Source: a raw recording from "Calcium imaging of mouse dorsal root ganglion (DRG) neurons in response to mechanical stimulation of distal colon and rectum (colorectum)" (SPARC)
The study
Colorectum, spinal nerves and T12 to S1 DRGs were removed together, still connected, and kept in Krebs solution at 32–34°C. Ganglia were filmed while the colorectum was distended, sheared by fluid flow or perfused with chemicals, to characterise the afferents' chemosensitivity and map their positions in the ganglia.

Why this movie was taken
It is one of many recordings, not chosen for its content, and may be uneventful. S1 ganglion, mouse 20201009, saline group; sex and age not given. VGLUT2 neurons express GCaMP6f (brighter when calcium rises). Only a small share of a ganglion's neurons serve the colon. The file name indicates graded distension (15 to 60 mmHg); onset times are not recorded. Widefield. Left: fluorescence, reduced in size. Right: same field, aligned, each spot's rise over baseline relative to its surroundings (black none, white 11%), lightly smoothed; it hides field-wide changes, and movement, focus shifts, debris or dust can light it up. 175 frames, one in 7 of 1225, so brief events may be missed. No time stamps; complete recordings in the series last about 30 to 35 s. Scale unknown.

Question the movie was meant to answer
Do any neurons in this ganglion change their calcium signal during colorectal distension, and if so, which, where and when?

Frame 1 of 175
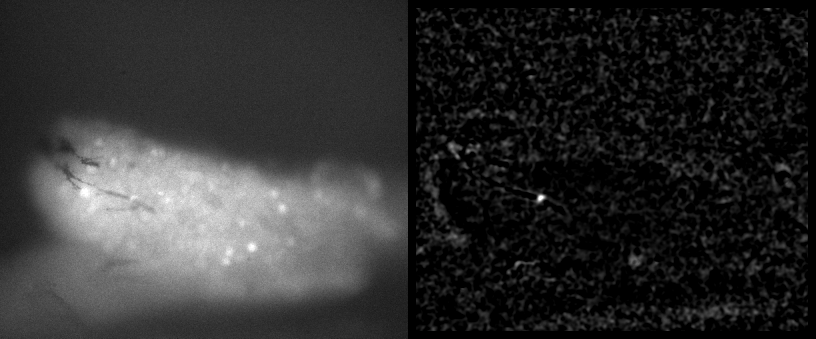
This S1 dorsal root ganglion houses the cell bodies of sensory neurons, each sending one axon branch to the periphery and another toward the spinal cord. A few supply the colorectum, where stretch would open mechanosensitive channels in their endings. Spikes would then travel up the still-connected nerve and, on invading the soma, open voltage-gated calcium channels, so GCaMP6f in VGLUT2 neurons should brighten. Graded distension tests which somata respond, and whether at low or only higher pressures.

At the start most of the ganglion is near its baseline. The broad glow probably combines resting GCaMP6f in many neurons with out-of-focus light and tissue autofluorescence. The few distinctly bright round somata may express more reporter or hold higher resting calcium, so brightness alone does not mark them as active.

One small spot already stands well above baseline, beside a dark strand (possibly a vessel, pigment or fibre) crossing the ganglion. It coincides with a small bright body, so it may be a neuron with raised calcium, spontaneous or evoked; but the strand's edge also shows in the map, so slight movement could contribute. A soma in the lower cluster of bright cells is faintly raised. Without a stimulus time, neither can be tied to distension.

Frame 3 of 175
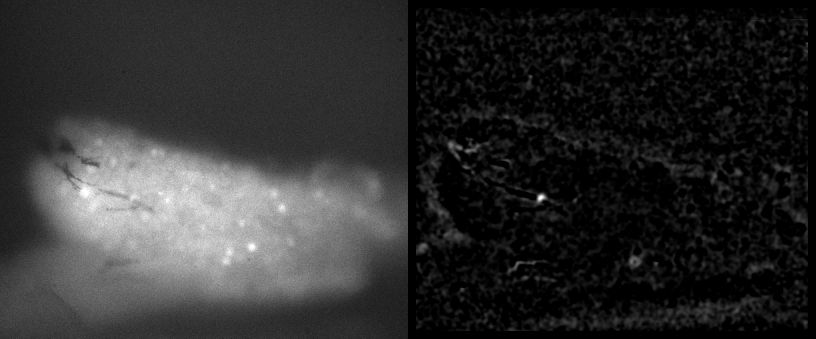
No new neuron visibly joins in over this interval, so the ganglion gives no sign yet of a recruited stretch response. If the recording runs the usual 30 to 35 s, only about 0.4 s has passed. A soma's calcium normally outlasts the spikes that raised it, because pumps and exchangers clear it slowly, so the steady signal of the small body beside the dark strand fits a neuron already loaded with calcium.

It fits a small displacement equally well, and that reading gains some weight: the edges of this strand and of the fainter one lower in the ganglion remain lit along with it, and calcium entry into a soma would not light those edges.

The faintly raised soma in the lower cluster now shows as a ring. GCaMP6f brightening in cytoplasm around a dimmer nucleus could produce this, but so could a slight focus change spreading the cell's rim, so I would treat its earlier rise as doubtful.

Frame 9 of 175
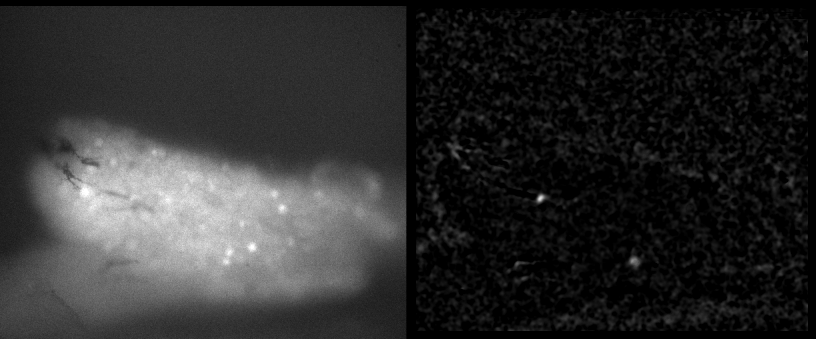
The ganglion is pulled out of its resting position at the end of this interval, and the first distension step is the likeliest cause. The tissue stays still for about 1.3 s, then slides by more than half a soma's width within about 0.4 s. Another distension recording of this same ganglion slides at the same moment, which fits a timed stimulus better than bath flow. A filling colorectum would tug on the still-connected nerve, so the movement can serve as a rough pressure marker, although pressure itself is not recorded.

The lowest soma of the lower cluster turns from a ring into a compact spot just as the tissue moves, while the total light from the cell hardly changes. Sharper focus therefore explains most of this change. The cell was already raised before the pull, so whatever calcium it holds was not evoked by this step.

The small body beside the strand holds level until the pull and then begins to dim, while the lit strand and border edges fade. Focus loss and calcium clearance both fit so far. No other soma clearly joins in.

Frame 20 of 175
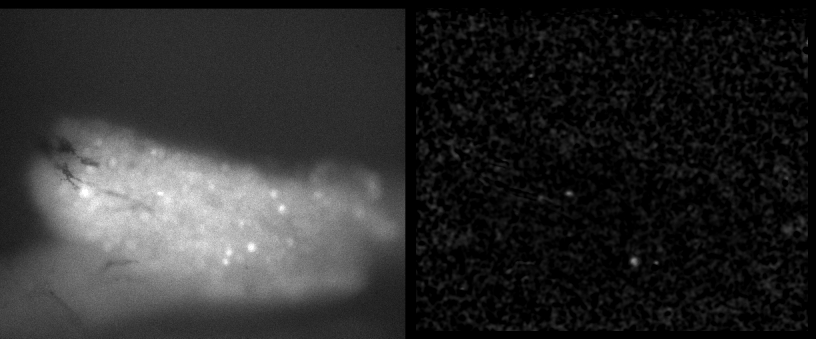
A different neuron now raises its calcium: a small soma near the end of the dark strand lights up within about 0.4 s and looks brighter in the fluorescence too. The same soma brightened briefly and more weakly about 1.5 s earlier, perhaps from one or a few spikes. Its soma-sized rise, while neighbouring cells stay dark and the ganglion holds almost still, fits spikes opening voltage-gated calcium channels better than tissue drift. It starts a little over 2 s after the ganglion was first pulled, a long delay for a simple stretch response.

Its neighbour, the small body beside the strand, fades to about half in 1 s and to a quarter of its starting level by the end. Because the tissue has stopped moving for most of this fade, calcium clearance after an earlier burst is now the better explanation.

The lower-cluster soma strengthens for about half a second and then loses roughly a quarter of its rise, as expected if firing slows and clearance gains. The tiny point beside it is probably dust, since a similar one appears outside the ganglion.

These cells change at different times, so no synchronous recruitment by distension is evident.

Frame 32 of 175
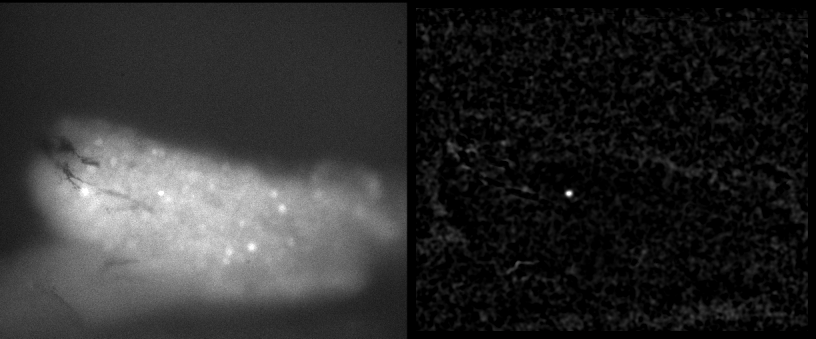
The small neuron near the end of the dark strand keeps accumulating calcium: its GCaMP6f signal climbs over about 2 s to the top of the map's 11% scale, and the soma also stands out more in the fluorescence. Such a prolonged climb suggests repeated spikes, each adding calcium before the last has cleared; in this type of preparation the calcium from one spike clears within 1 to 2 s, and firing above 0.5 Hz makes it sum (PMC6513768).

The lower-cluster soma does the opposite: it holds at first, then falls to near baseline over about 1.5 s and dims in the fluorescence. Its firing probably stopped or slowed, letting clearance win. The point beside it outlasts this fade, supporting dust.

Only at the end does the ganglion slip back to its resting position, relighting its border and strands, so that movement cannot explain either neuron's earlier change. The pull lasted about 25 sampled frames, close to the 5 s steps published for this preparation, so this is probably the end of the first distension step. One cell rising while another falls under the same probable pressure suggests independent activity rather than a shared stretch response.

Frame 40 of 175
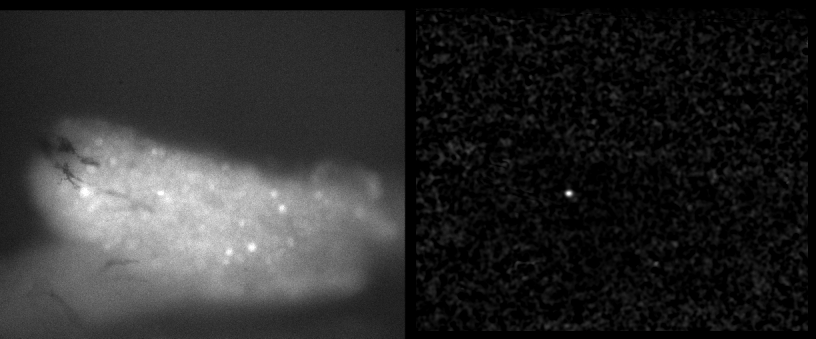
The small neuron near the end of the dark strand keeps its calcium high through this interval, about 1.6 s, although the ganglion has just been released from its first pull. Its GCaMP6f signal stays near the top of the map's 11% scale, which would hide any further rise. Continued spiking that replaces calcium as fast as pumps and exchangers remove it could sustain this; slow clearance after an earlier burst could look similar over so short a time. Either way, the signal outlasts the probable first distension step, so it does not simply follow pressure.

The ganglion's border and strands stay lit while the tissue rests, then almost vanish in the last sampled step as it is pulled away again, probably by the second distension step. The soma barely changes across that movement, so displacement is a poor explanation for its signal.

The lower-cluster soma shows no renewed rise, so its earlier fade persists. A faint point near that cluster appears only at the end and is too small and brief to call a response.

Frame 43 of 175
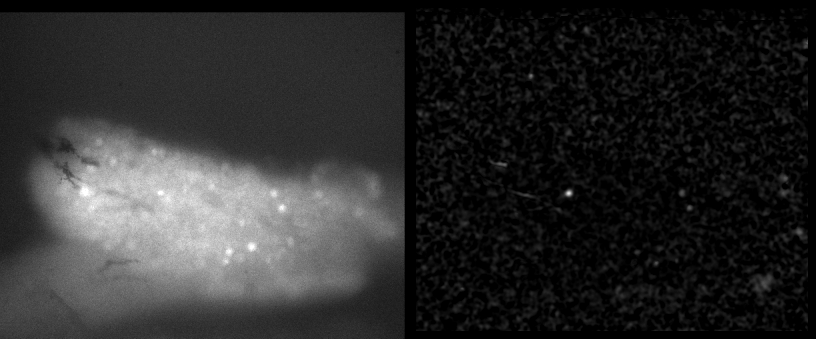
The ganglion is pulled further from rest than before, probably by the second, stronger distension step, and two bright somata toward the narrow end become faintly raised together within one sampled step (about 0.2 s). Movement explains this better than shared firing. The dark strand's edges and a speck outside the tissue light up over the same frames, and calcium entry into neurons would not do that. The light in these two cells becomes more concentrated rather than clearly greater in total, as refocusing predicts. Still, a small stretch-evoked calcium rise in this pair is not excluded; persistence after the tissue settles would support it.

The small neuron near the end of the dark strand remains the clearest active cell, though its GCaMP6f signal eases as the pull arrives. Its firing may be slowing so that clearance gains, but the same shift could lower the signal. It was already high before this step, so the step did not start it.

The faint point near the lower cluster persists briefly, then weakens.

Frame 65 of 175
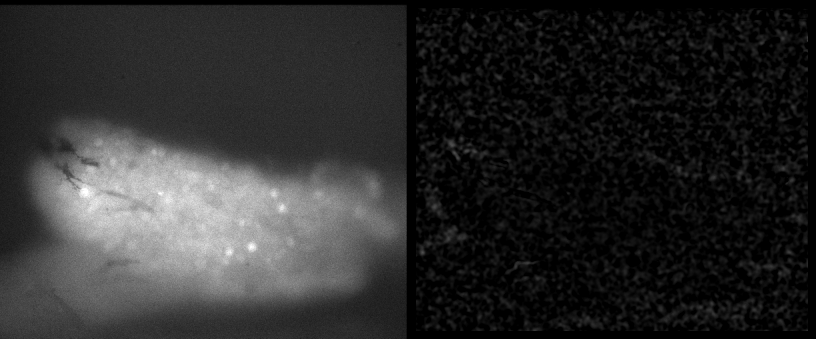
The small neuron near the end of the dark strand clears its calcium: its GCaMP6f signal drops by more than half in about 1.5 s, and the soma dims in the fluorescence. A smaller rise then lifts it for about 1 s before it fades again, probably a few extra spikes. The pull on the ganglion stays constant throughout, so neither the fall nor this brief return comes from movement. The main burst fades while probable distension pressure is held, the opposite of what a sustained stretch response would do.

A small faint body just beyond the lower cluster's brightest cell, toward the narrow end, also rises by a few percent for about 1.5 s late in the pull and has mostly faded before the tissue moves. It may be another neuron firing one or a few spikes.

The pair toward the narrow end stays faintly raised until the last sampled step, then vanishes along with the strand's edges, the corner patch and the speck outside the tissue as the ganglion slips back, about 5 s after this pull began. Clearance would not switch off cells and non-neuronal structures together, so the pair's rise was probably displacement or focus. No large group of stretch-sensitive afferents is evident.

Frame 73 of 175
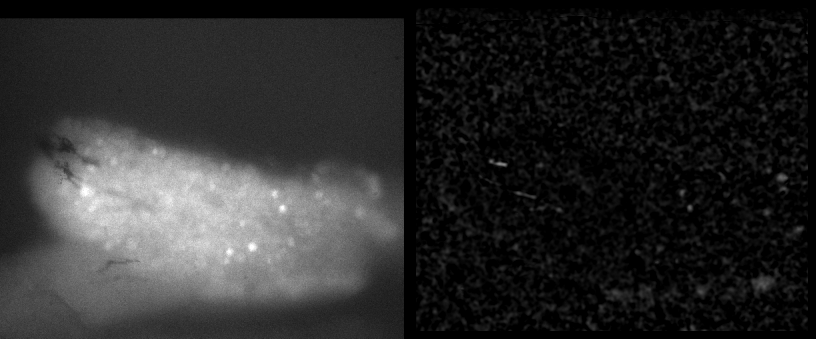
No neuron shows a convincing calcium response while the ganglion rests between pulls: for about 1.4 s the somata stay near baseline and only strand edges and the ganglion's border are faintly lit. The small neuron near the end of the dark strand does not resume its rise.

In the last sampled step the whole ganglion jumps further than in either earlier pull, and the pair toward the narrow end lights up again with strand segments, the diffuse lower-corner patch and patches at the narrow tip. This repeats the pattern that vanished when the tissue last slipped back, so the pair's apparent rise seems tied to tissue position rather than spiking. Focus changes too: the long strand blurs while the lower one sharpens, and the small neuron near the strand's end, faint but still visible, blurs out at once, too abruptly for calcium clearance.

Each pull so far has been larger than the last, and another recording of this ganglion jumps at the same point. A third, stronger distension step tugging the nerve therefore explains the movement better than bath flow.

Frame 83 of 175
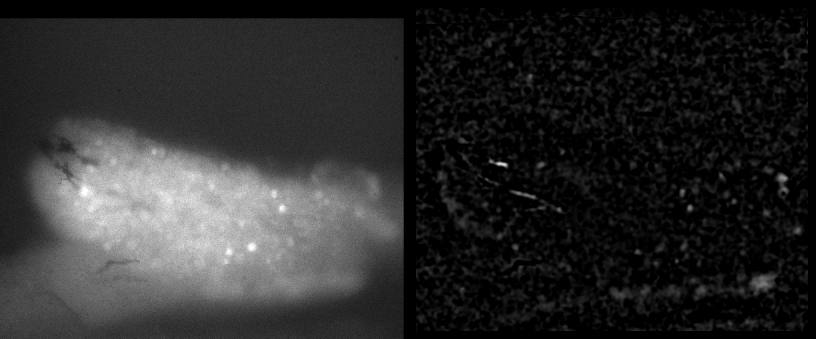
The ganglion stays pulled, probably by held colorectal pressure, and for about 2 s no neuron starts a strong calcium response. The pair toward the narrow end holds its faint rise almost unchanged, and a soma in the lower cluster joins weakly at once, then eases. Displacement remains the simpler explanation, because the strand edges, lower border and diffuse corner patch stay lit too, and the rounded end's border joins them. In another recording of this ganglion, focused differently, the brighter cell of this pair dims during the same pull, which focus can do and calcium entry would not.

Persistence after settling would have supported calcium in the pair, but that test fails while the tissue remains displaced. At the narrow tip, a lit patch strengthens and a dark-centred ring appears beside it, probably from the same shift or defocus.

The small faint body beyond the lower cluster rises again by a few percent at the end of this interval, under a steady pull. This is only weak evidence, but one or a few stretch-evoked spikes could look like this. The small neuron near the end of the dark strand, now blurred, shows no second burst.

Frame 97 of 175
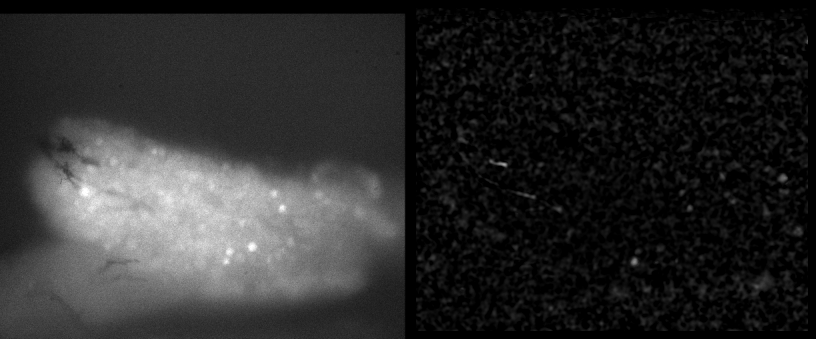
Two neurons raise their calcium late in the third pull. The lowest soma of the lower cluster, near baseline at first, lights up within about 0.4 s, strengthens, and holds for roughly a second, also brightening in the fluorescence. The border, strand edges and narrow-end pair barely change during this rise, so displacement is a poor explanation; a renewed volley of spikes reopening voltage-gated calcium channels is more likely. Its immediate neighbour shows no comparable rise.

About half a second earlier, the blurred small neuron near the long strand's end brightens as a soft ring for about 1 s and then fades. The tissue is still at that moment, so this is probably a brief burst seen out of focus.

At the end the ganglion slips back, and the pair, corner patch, border and strand edges weaken together, supporting displacement for the pair. The lowest soma dims as well but stays distinctly raised.

Both rises begin roughly 2.5 to 3 s after the ganglion was pulled. Stretch afferents usually fire as pressure rises, so this delay favours spontaneous firing, although a late response to held pressure is not excluded.

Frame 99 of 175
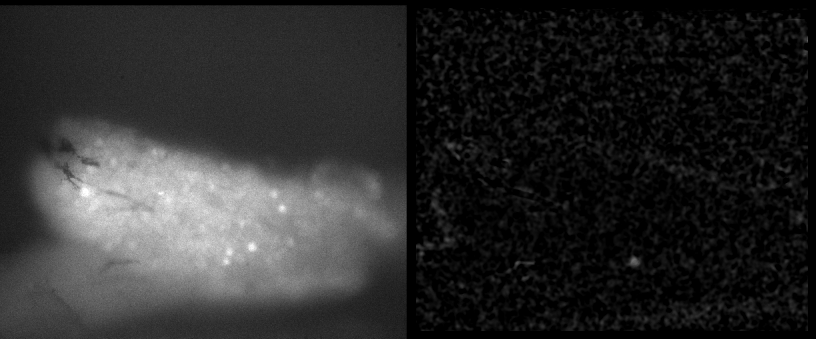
The lowest soma of the lower cluster keeps its calcium raised while the ganglion returns to rest, which strengthens the case for a real episode of activity. Its GCaMP6f spot looks slightly broader and softer, probably from refocusing, but the total light from the cell does not fall over about 0.4 s. Continued spikes could sustain it, or calcium from the earlier volley may simply not have cleared yet. Its signal outlasts the pull, so it does not track probable pressure closely.

The pair toward the narrow end instead drops to near baseline in one sampled step, together with the corner patch, the narrow-tip patches and the lowest soma's faintly lit neighbour. Clearance would hardly empty so many cells at once, so displacement explains these best. The long strand sharpens, and the small neuron near its end, lost to blur at the earlier jump, reappears at once in the fluorescence without a clear rise in the map: its dimness during the pull was largely a matter of focus.

Only one neuron therefore looks clearly active as the probable third distension step ends.

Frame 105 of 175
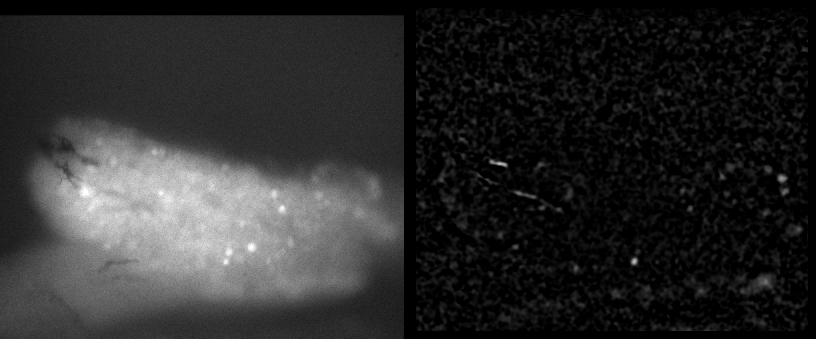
The small neuron near the end of the dark strand starts another calcium episode while the ganglion is at rest. Its spot emerges weakly and strengthens over about 0.6 s as the adjoining strand edges stay faint, which favours spikes opening voltage-gated calcium channels over displacement. The rise is smaller than its first burst, suggesting fewer spikes. It begins about a second before the ganglion next moves, so the next distension step cannot have caused it.

The ganglion then jumps again, probably as the fourth step starts, and this spot dissolves within one sampled step as the soma blurs in the fluorescence. Its calcium probably did not clear that fast; focus loss hides whether firing continued.

The lowest soma of the lower cluster stays active through the rest period and the jump, its spot becoming more compact as focus changes. The narrow-end pair, narrow-tip patches and corner patch relight together, repeating the displacement pattern.

Both neurons are thus raised between pulls as well as during them, which fits spontaneous firing better than simple stretch sensitivity.

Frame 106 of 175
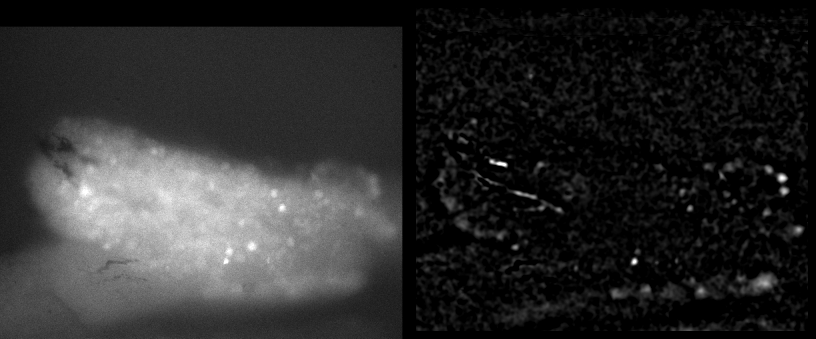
The ganglion completes its largest pull yet within one sampled step (about 0.2 s), probably as the strongest distension step takes hold, and this displacement, rather than new spiking, best explains why many somata brighten together. The narrow-end pair strengthens and several fainter cells around it emerge, but the lower border, corner patch and strand edges intensify at the same moment. The long strand blurs as the lower one sharpens, so tissue depth has changed too. The apparent rises grow with the size of the pull, as displacement predicts. A distension step could both tug the nerve and recruit afferents at once, so small calcium rises hidden among these cells are not excluded.

The lowest soma of the lower cluster also becomes brighter and crisper. It was already active, but this extra gain is refocusing, since the total light from the cell does not increase and its neighbour rises faintly with it. The small neuron near the end of the dark strand is now a faint blurred ring, so a small change in its firing would be hard to see.

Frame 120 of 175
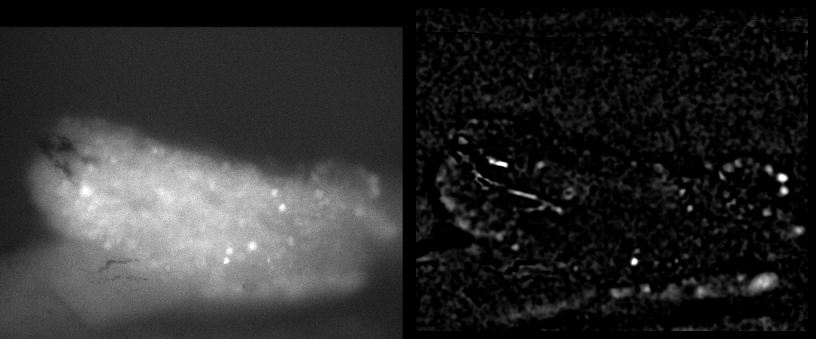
The ganglion is held in its largest pull for nearly 3 s, and no strong new neuron is recruited by what is probably the highest pressure. The lowest soma of the lower cluster keeps its calcium high without a lasting decline. A single brief volley should have begun to clear by now (1 to 2 s in this type of preparation, PMC6513768), so repeated spikes are probably topping it up. Sharper focus adds to its signal here, but it was active before the pull.

The small faint body beyond the lower cluster brightens by a few percent for about 1 s soon after the pull and then fades while the tissue holds still. One or a few stretch-evoked spikes could do this, though the change is close to the limit of detection.

The narrow-end pair holds steady, while the corner patch strengthens over the first second and the rounded end's border becomes more continuous, which fits slight further drift or refocusing. Near the long strand's end, a dark-centred ring sits where the small active neuron lies and strengthens a little. It is probably that cell out of focus, perhaps still holding raised calcium.

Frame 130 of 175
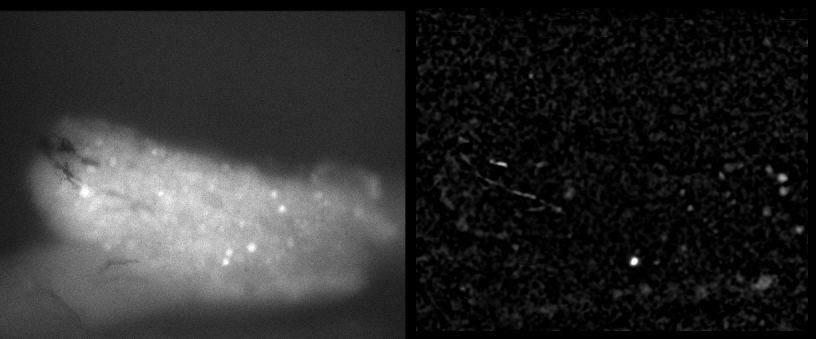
The lowest soma of the lower cluster keeps its calcium high for another 2 s, extending this episode beyond 8 s. Repeated spikes are probably still replacing the calcium that pumps and exchangers remove. Its GCaMP6f signal sits at the top of the map's scale, so changes in firing rate could be hidden.

The small faint body beyond the lower cluster flickers up by a few percent twice while the ganglion is still held, which fits low-rate firing in a neuron under pressure, with low confidence.

In the last sampled step the ganglion slips back, about 5 s after this pull began, so the fourth distension step is probably ending. The narrow-end pair, fainter somata, lower border and corner patch weaken together, whereas the lowest soma hardly changes, so most of those other rises came from displacement. The faint remainder in the pair fits an incomplete return.

The small neuron near the long strand's end comes back into focus with a still diffuse rise, so its calcium has not fully cleared while it was blurred. Neither active neuron switches off with the probable pressure.

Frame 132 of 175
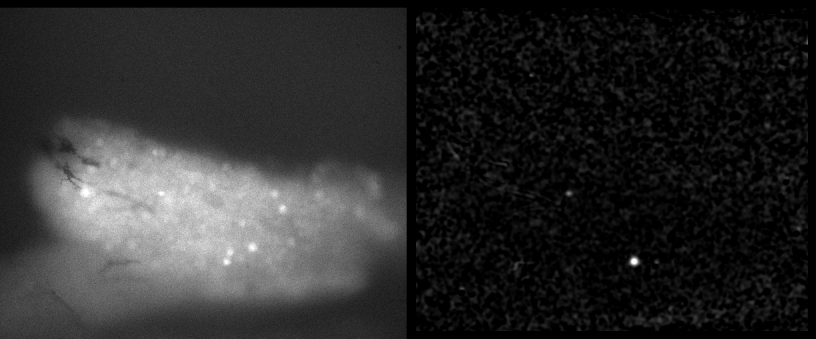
Two neurons still hold raised calcium as the ganglion finishes settling back after its largest pull, within about 0.4 s. The lowest soma of the lower cluster keeps its strong GCaMP6f signal, only slightly softer at its edge, while the narrow-end pair, the fainter somata, the corner patch and the lower border fade step by step towards the map's background. The faint remainder in the pair has therefore gone along with the strand edges, which makes displacement its likeliest cause.

Near the long strand's end, the small neuron's diffuse rise tightens into a compact, modest spot as the strand edges weaken. The sharpening is probably refocusing rather than a new burst, and the calcium it reveals could be left from firing hidden by the blur, or kept up by continued low-rate firing.

Both cells stay raised just after the probable end of distension. An afterdischarge could do this, but since each was already raised before the last pull, activity independent of pressure is the simpler reading.

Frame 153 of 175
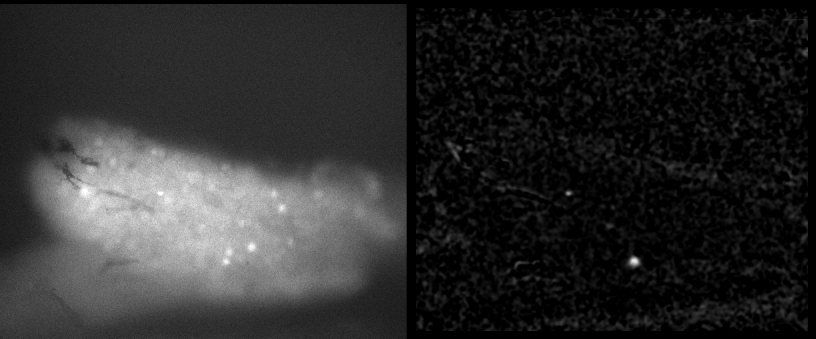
The lowest soma of the lower cluster keeps its calcium raised for roughly another 4 s, carrying this episode to about 13 s, although the ganglion has been released and only creeps slowly towards its resting position. Its GCaMP6f signal eases gradually by about 15% as its edge softens. Repeated spikes have probably been sustaining it; they may now be slowing so that clearance gains a little, although slight defocus could also lower the signal.

The small neuron near the long strand's end gains calcium again over about 2 s, holds briefly, then eases. The strand edges mostly light up afterwards and stay lit as the soma dims, so displacement matches its course poorly. A further group of spikes probably added calcium, this time with no pull on the ganglion.

The narrow-end pair stays at the map's background, so nothing supports a shared response. If the fourth pull marked the last distension step, both cells are firing without applied pressure, which favours spontaneous activity or a slow after-effect over sustained stretch.

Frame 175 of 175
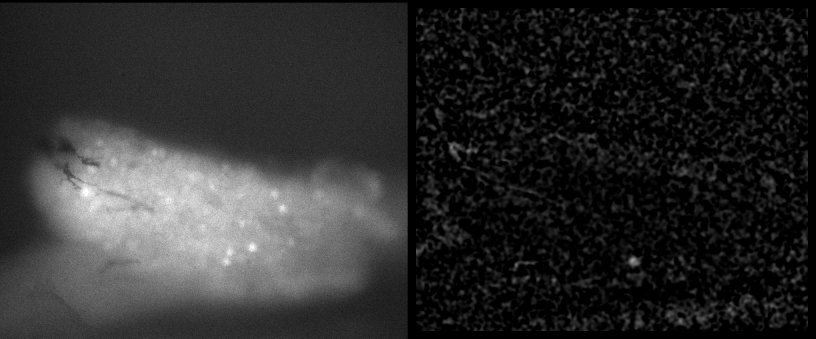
Both active neurons now lose calcium, at different times. The small neuron near the long strand's end holds a modest, fluctuating GCaMP6f signal for about 1.6 s, then falls to background over about 1.4 s and stays there. The strand edges remain lit after it has gone, so displacement explains this poorly; its firing has probably stopped.

The lowest soma of the lower cluster declines more gradually, dimming in both map and fluorescence, as expected if its firing is slowing and clearance gaining. It is still raised when the recording ends, about 17 s into this episode. The last steps look steepest, but the map is grainier there, so their size is uncertain.

Across the movie these two neurons show the clearest repeated calcium episodes, while the narrow-end pair's changes track the four pulls on the ganglion. If those pulls mark the distension steps, neither neuron follows pressure: both were raised between pulls and after the last one. They are more likely spontaneously active than colorectal responders. The faint body beyond the lower cluster, which flickered up during the second to fourth pulls, is the better but much weaker candidate.

